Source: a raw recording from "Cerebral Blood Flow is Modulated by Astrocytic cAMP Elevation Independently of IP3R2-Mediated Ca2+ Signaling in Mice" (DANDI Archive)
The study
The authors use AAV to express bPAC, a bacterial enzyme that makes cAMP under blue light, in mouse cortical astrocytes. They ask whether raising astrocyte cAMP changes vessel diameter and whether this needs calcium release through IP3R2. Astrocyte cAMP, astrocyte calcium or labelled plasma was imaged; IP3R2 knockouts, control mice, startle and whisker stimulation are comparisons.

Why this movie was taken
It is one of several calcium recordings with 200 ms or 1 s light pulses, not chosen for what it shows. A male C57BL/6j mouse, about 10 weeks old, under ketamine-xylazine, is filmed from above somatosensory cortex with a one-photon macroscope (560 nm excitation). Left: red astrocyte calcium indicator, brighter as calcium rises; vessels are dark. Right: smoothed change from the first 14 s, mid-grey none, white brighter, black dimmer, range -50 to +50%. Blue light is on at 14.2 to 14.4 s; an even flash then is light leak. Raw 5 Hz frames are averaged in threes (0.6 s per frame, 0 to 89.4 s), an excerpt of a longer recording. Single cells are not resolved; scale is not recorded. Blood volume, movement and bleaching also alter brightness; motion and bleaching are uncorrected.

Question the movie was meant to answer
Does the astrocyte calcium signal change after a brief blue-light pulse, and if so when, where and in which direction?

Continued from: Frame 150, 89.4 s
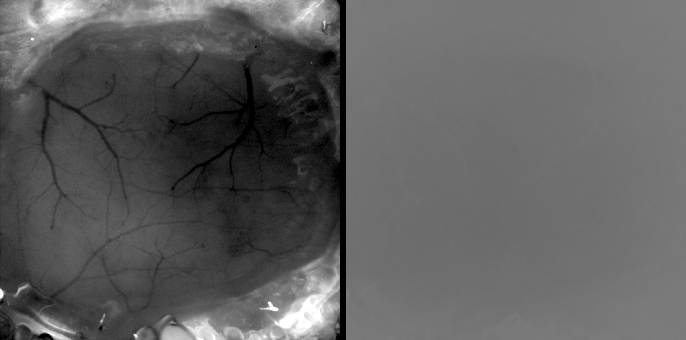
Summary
Astrocytes raise calcium mainly by IP3-driven release from stores and lower it by pumping. Here bPAC should add cAMP during and after the blue pulse, although cAMP was not measured. Astrocyte calcium showed no event before 14.2 s, only a slow field-wide sink of about 1%. After the light-leak flash at 14.4 s, a gain of about 3% remained in cortex at 15.0 s and grew in darkness to about 17% at 15.6 s and, by 16.8 s, 39% in central and 47% in left-central cortex. Central tissue peaked at about 17.6 s (42%), left-central at about 18 s (at least 52%), and lower-left and opposite cortex at about 18.6 s. No sharp front crossed the field, but weaker tissue rose and turned later. Calcium then fell with a time constant near 5 s, to 16 to 23% at 23.4 s in the stronger regions, as expected if release had mostly stopped and pumps were clearing the rest. From about 26 s the responsive cortex slowed to a time constant of roughly 11 to 13 s, leaving 5 to 7% at 34.2 s and about 2% at 42.0 s. The signal crossed baseline at about 45 s and settled 7 to 8% below it in central and left-central cortex from about 66 s to the end. Large pial vessels kept their calibre.

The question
Yes: the astrocyte calcium signal rises after the pulse, clearly in this recording, and the other bPAC recordings examined from this dataset show a similar rise. The 14.4 s flash is mostly leak, and 15.0 s is ambiguous, but growth in darkness from 15.6 to 18.0 s shows the rise, and the fall to 42.0 s its decay. It covers the exposed cortex, strongest left-centrally and weaker and slightly later toward the margins, though that pattern may reflect light or expression. The later decrease (about 45 to 89.4 s) is only partly answered, because blood volume, bleaching or drift could dim the indicator. The movie does not show that cAMP caused the rise or that IP3R2 is required; mice without bPAC and knockouts would test these.

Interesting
1. Calcium turns over three to four seconds after light, although in neurons cAMP-gated currents after a bPAC flash take about 10 s to halve (PMC8522238). Release may inactivate or stores may run down while cAMP stays high. The early turnover is clear; the mechanism is a guess. Matched cAMP imaging, a second pulse at varied delays and store-calcium imaging would test it.

2. Decay has two phases: about 5 s, then a slower shoulder in the cortex that responded most but not on the opposite side. All five other recordings also show a slower late phase, and in the same mouse a 1 s pulse delays the return to baseline from about 44 to 62 s. Longer-lasting cAMP could sustain a little release; less blood in small vessels could mimic it. The shoulder is clear, its cause is not.

3. The signal ends below baseline while large pial vessels look unchanged, and all six recordings end 5 to 11% down. The dip is repeatable, but its cause is very uncertain: calcium could be lower, small vessels could hold more blood, or bleaching, hinted at before the pulse, could supply part of it. A calcium-insensitive red protein, no-light recordings and labelled plasma would separate these.

